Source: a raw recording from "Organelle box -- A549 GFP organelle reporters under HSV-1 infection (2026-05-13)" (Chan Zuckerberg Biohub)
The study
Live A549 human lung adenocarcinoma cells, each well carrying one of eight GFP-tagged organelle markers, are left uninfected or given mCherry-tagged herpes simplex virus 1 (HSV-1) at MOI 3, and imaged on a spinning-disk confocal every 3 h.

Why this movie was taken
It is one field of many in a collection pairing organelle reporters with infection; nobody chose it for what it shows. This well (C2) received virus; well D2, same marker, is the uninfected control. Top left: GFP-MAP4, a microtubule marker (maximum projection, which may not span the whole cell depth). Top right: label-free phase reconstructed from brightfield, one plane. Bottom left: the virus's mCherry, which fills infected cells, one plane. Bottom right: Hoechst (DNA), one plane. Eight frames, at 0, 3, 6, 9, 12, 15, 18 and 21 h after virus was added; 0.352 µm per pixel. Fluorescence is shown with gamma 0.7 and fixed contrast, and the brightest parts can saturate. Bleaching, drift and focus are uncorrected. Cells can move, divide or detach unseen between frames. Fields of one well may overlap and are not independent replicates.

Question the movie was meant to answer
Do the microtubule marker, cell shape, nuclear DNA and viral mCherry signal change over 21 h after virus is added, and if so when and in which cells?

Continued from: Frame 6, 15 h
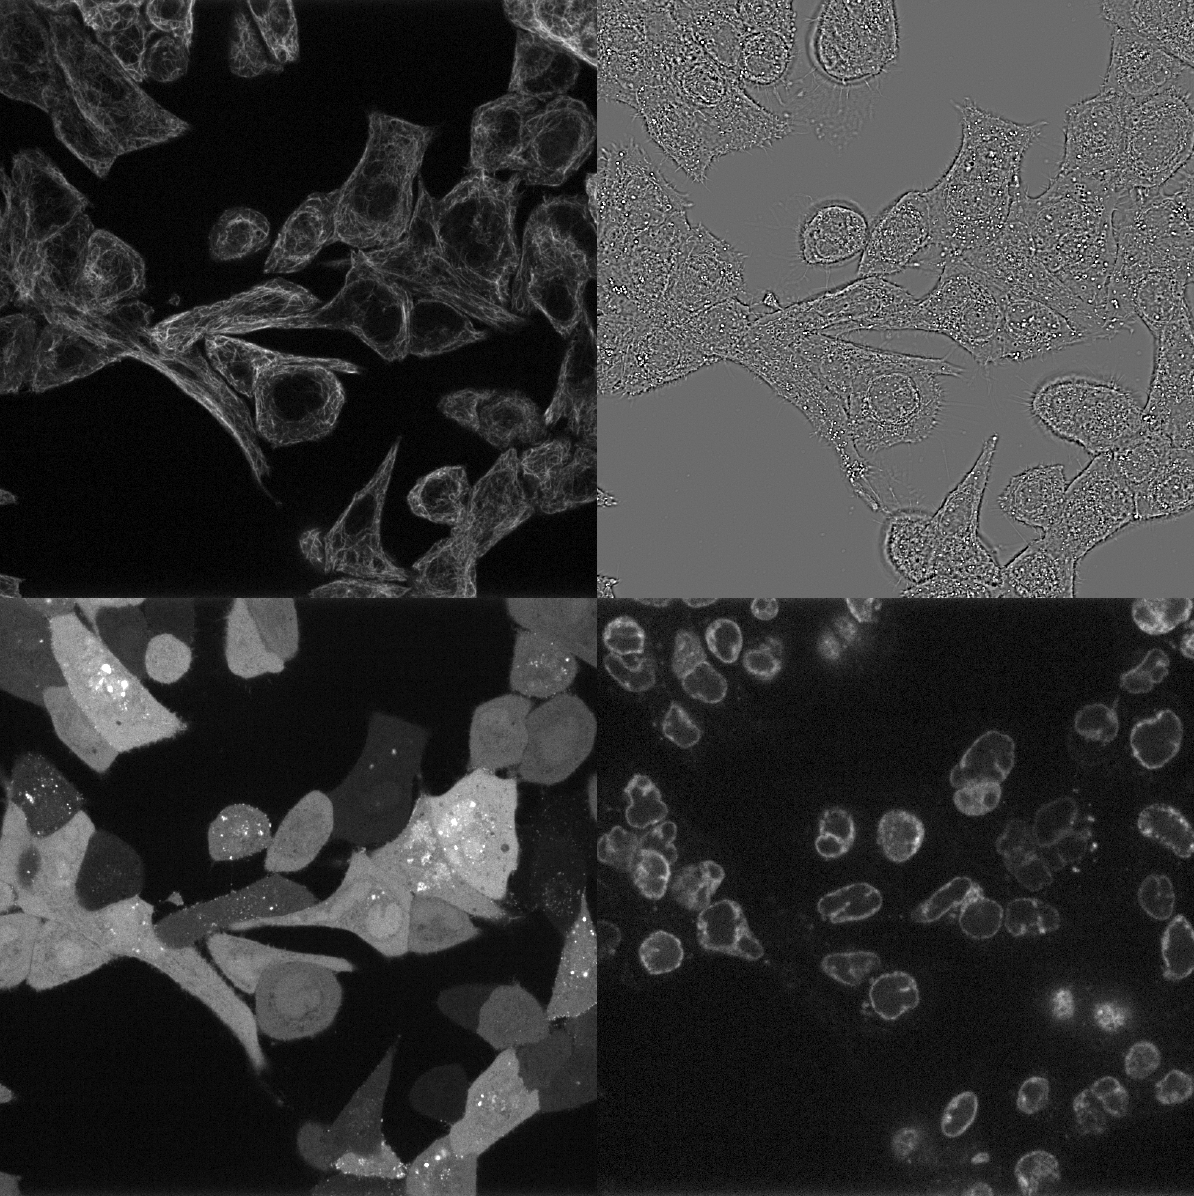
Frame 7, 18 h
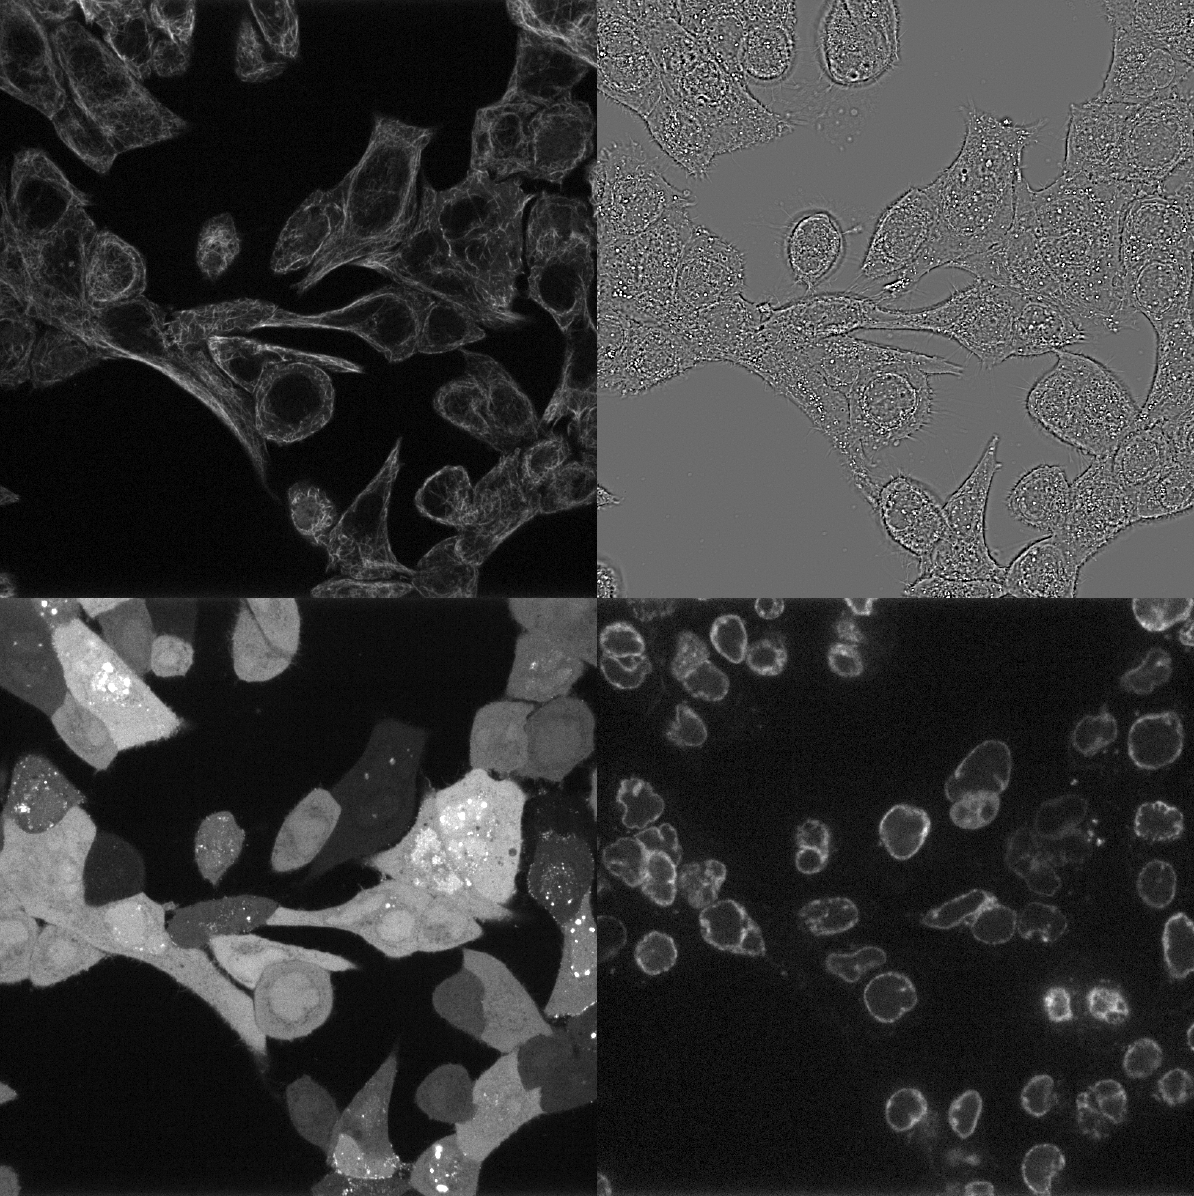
The infected cells are still mostly intact and are moving deeper into late infection. The long-tailed positive cell in the island centre and its dimmer right-hand neighbour had a clear mCherry step between them at 15 h; both now sit near one level with at most a faint boundary. Cytoplasmic mixing after glycoprotein-driven fusion could do this, but the neighbour could equally have caught up independently, and their nuclei keep separate MAP4 cages.

Nuclear remodelling continues: the oval positive cell above them, positive since 9 h, has changed from granular chromatin to a smooth Hoechst rim, consistent with expanding replication compartments. The very dim cell beside it also has a rimmed nucleus, so low reporter does not mean early infection. No cell has shown a mitotic figure since 6 h, whereas uninfected islands still do; HSV-1 elsewhere nearly abolishes mitosis by 6 h (PMC6584977).

Rounding is not uniformly one-way. The small ball has become pointed but stays retracted, whereas the rounded cell below the marginal cell has spread again around a rimmed nucleus. In that cell diffuse MAP4 now fills the nucleus, which had excluded it. mCherry puncta have enlarged in the brightest cells. Microtubules remain filamentous, but mean MAP4 is about 40% below its 0 h level, against 9 to 16% in uninfected fields, so bleaching alone is a poor explanation; viral host shutoff or cell retraction may contribute.

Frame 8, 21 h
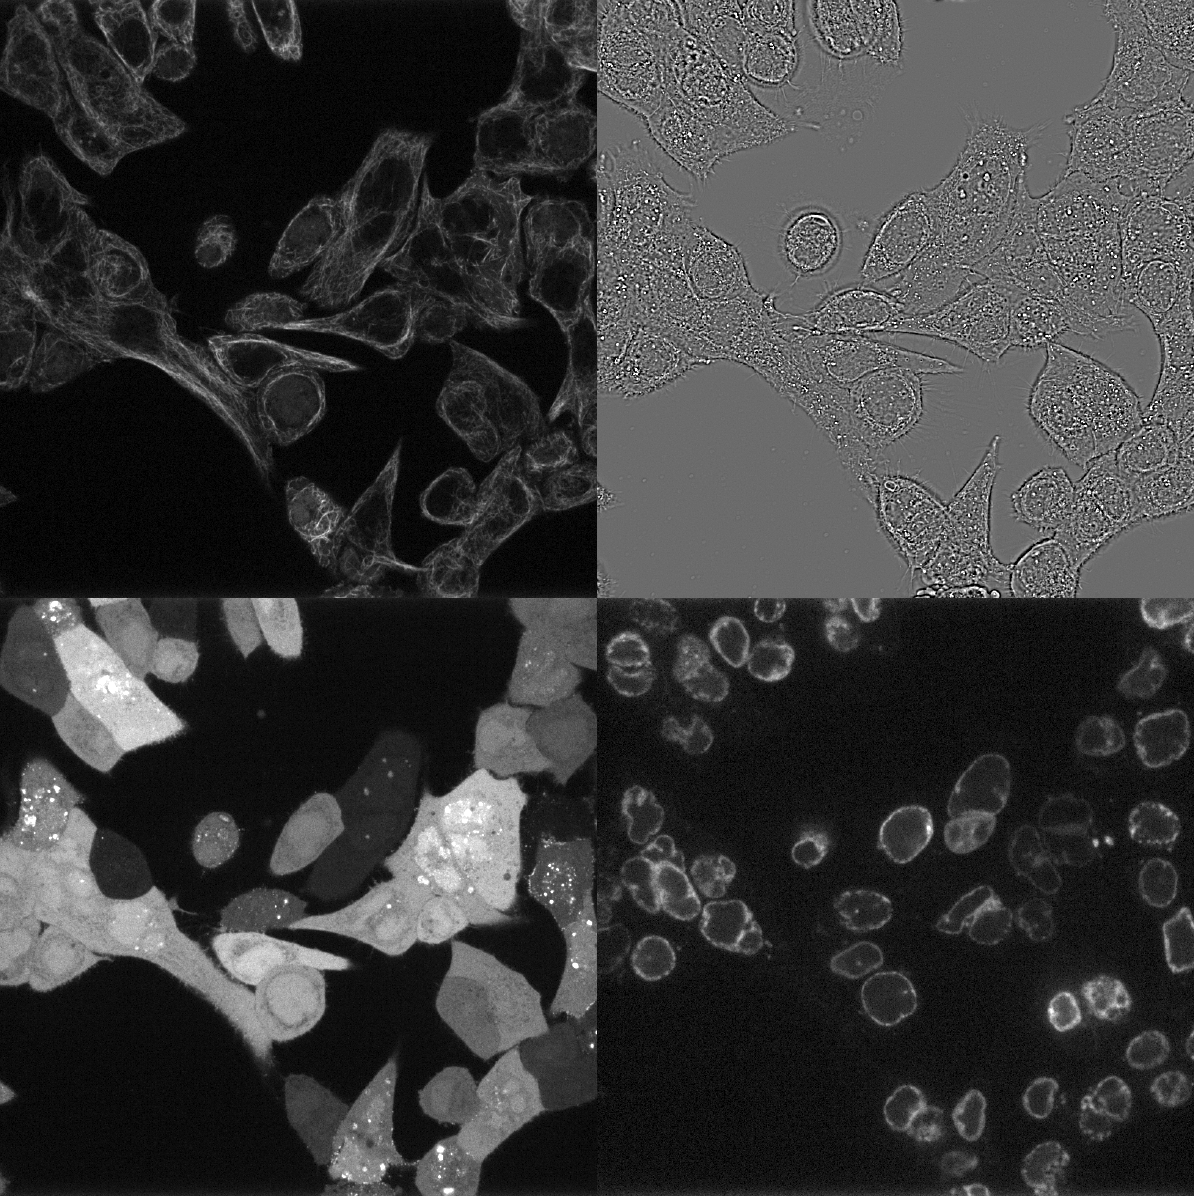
The culture ends in late infection with most cells still attached and retaining mCherry, so cell shape and nuclear structure change well before mass lysis. A new failure appears in the nuclear barrier: in several infected cells, including the round cell beside the long tail, the oval cell and the small ball, diffuse MAP4 now lies inside nuclei that had excluded it. In the round cell nuclear MAP4 has risen about threefold since 18 h, to nearly the level around the nucleus. HSV-1 elsewhere dilates nuclear pores and impairs the envelope (PMC6584977), so leakage is a good guess, though MAP4 released from microtubules could also be imported. The Hoechst rim stays closed, so this is not mitotic breakdown.

The round cell's nucleus has also swollen, with mCherry filling it to the Hoechst rim. The small ball has rounded fully; one of its two nuclear lobes stays a sharp ring while the other is blurred, probably out of plane rather than lost. The dim central cell has shortened into an oval, leaving fine fibres where it held its left neighbour. Retraction remains selective: the very dim large cell is still broadly spread with long filaments.

The 18 h fusion reading weakens: the tailed cell's right-hand neighbour now has its own rounded outline and is brighter than it, so independent catch-up is likelier. The left cluster's even mCherry still favours fusion.

MAP4 persists as cages and bundles, with thick curved ones in a dim lower cell. Uninfected islands instead end nearly confluent, dividing, with granular nuclei and no mCherry, which supports virus as the cause.

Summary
A549 cells use microtubules to organise their cytoplasm and hold their shape, and in other work HSV-1 rides them to the nucleus, where it replicates. Here, cells at 0 and 3 h had filamentous MAP4 arrays and no detectable mCherry; at least one divided. By 6 h about a dozen cells clearly expressed mCherry, several with Hoechst rims around dark nuclear interiors, and the islands began to narrow. Positive cells had roughly doubled by 9 h and made up nearly the whole island by 12 h, when rims already predominated. This asynchrony probably reflects differing viral doses and start times, though progeny virus may have contributed later. At 15 h at least four positive cells rounded; one spread again by 18 h and another was a compact ball at 21 h, yet most cells remained attached and retained mCherry. Microtubules became perinuclear cages and bundles rather than disappearing, unlike the ICP0-driven dismantling reported in Vero cells (PMC2882321), and late on MAP4 entered some nuclei. Viral replication compartments pushing chromatin outward, followed by loss of adhesion and of the nuclear barrier, is the likeliest account.

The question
All four features change, and the uninfected well shows none of the same combination. mCherry is absent at 0 and 3 h, patchy at 6 h and nearly island-wide by 12 h; three uninfected fields stay dark for 21 h. Hoechst rims appear in some positive cells at 6 h and predominate from 12 h, while uninfected nuclei stay granular and keep dividing; here no mitotic figure is seen after 6 h. MAP4-covered area shrinks from 71% at 3 h to 56% at 21 h, beginning by 6 h even in cells without clear mCherry, whereas uninfected islands spread to 83 to 97%. Rounding follows at 15 h. MAP4 rearranges most clearly from 12 h and dims by about 44% over the movie, against 8 to 12% without virus, so bleaching is at most a small part. Two other infected fields agree, but all come from one well, so replicate wells and single-cell tracking are still needed.

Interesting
1. The large dim cell in the island centre has one rimmed nucleus by 9 h, beside a second that stays granular with small holes, and its mCherry barely rises from 9 to 21 h while it remains spread. Reporter output may be uncoupled from replication, and two nuclei in one cytoplasm may progress separately. The mismatch is clear, its cause uncertain. Tracking cells, then staining ICP4, ICP8 and newly made viral DNA, would test this.

2. In the round cell beside the long tail the nuclear section grows from about 240 to 320 µm² between 12 and 21 h, and MAP4, excluded until 18 h, then fills it. Nuclear enlargement fits other HSV-1 work (PMC6832731); MAP4 entry may mean leaky pores or a freed, imported pool. I am confident of the change in single-plane size and MAP4 signal, less so of mechanism. Test with 3D lamin imaging, an inert fluorescent cargo too large for intact pores, and a viral polymerase inhibitor.

3. mCherry puncta cluster beside nuclei and enlarge in bright cells, while barely positive cells carry small ones at 12 h. They could be lysosomes concentrating acid-resistant mCherry, aggregates or captured viral material. Their presence is certain, their identity unknown. LAMP1, LC3 and viral glycoprotein staining, plus purified virus with expression blocked, would separate these.

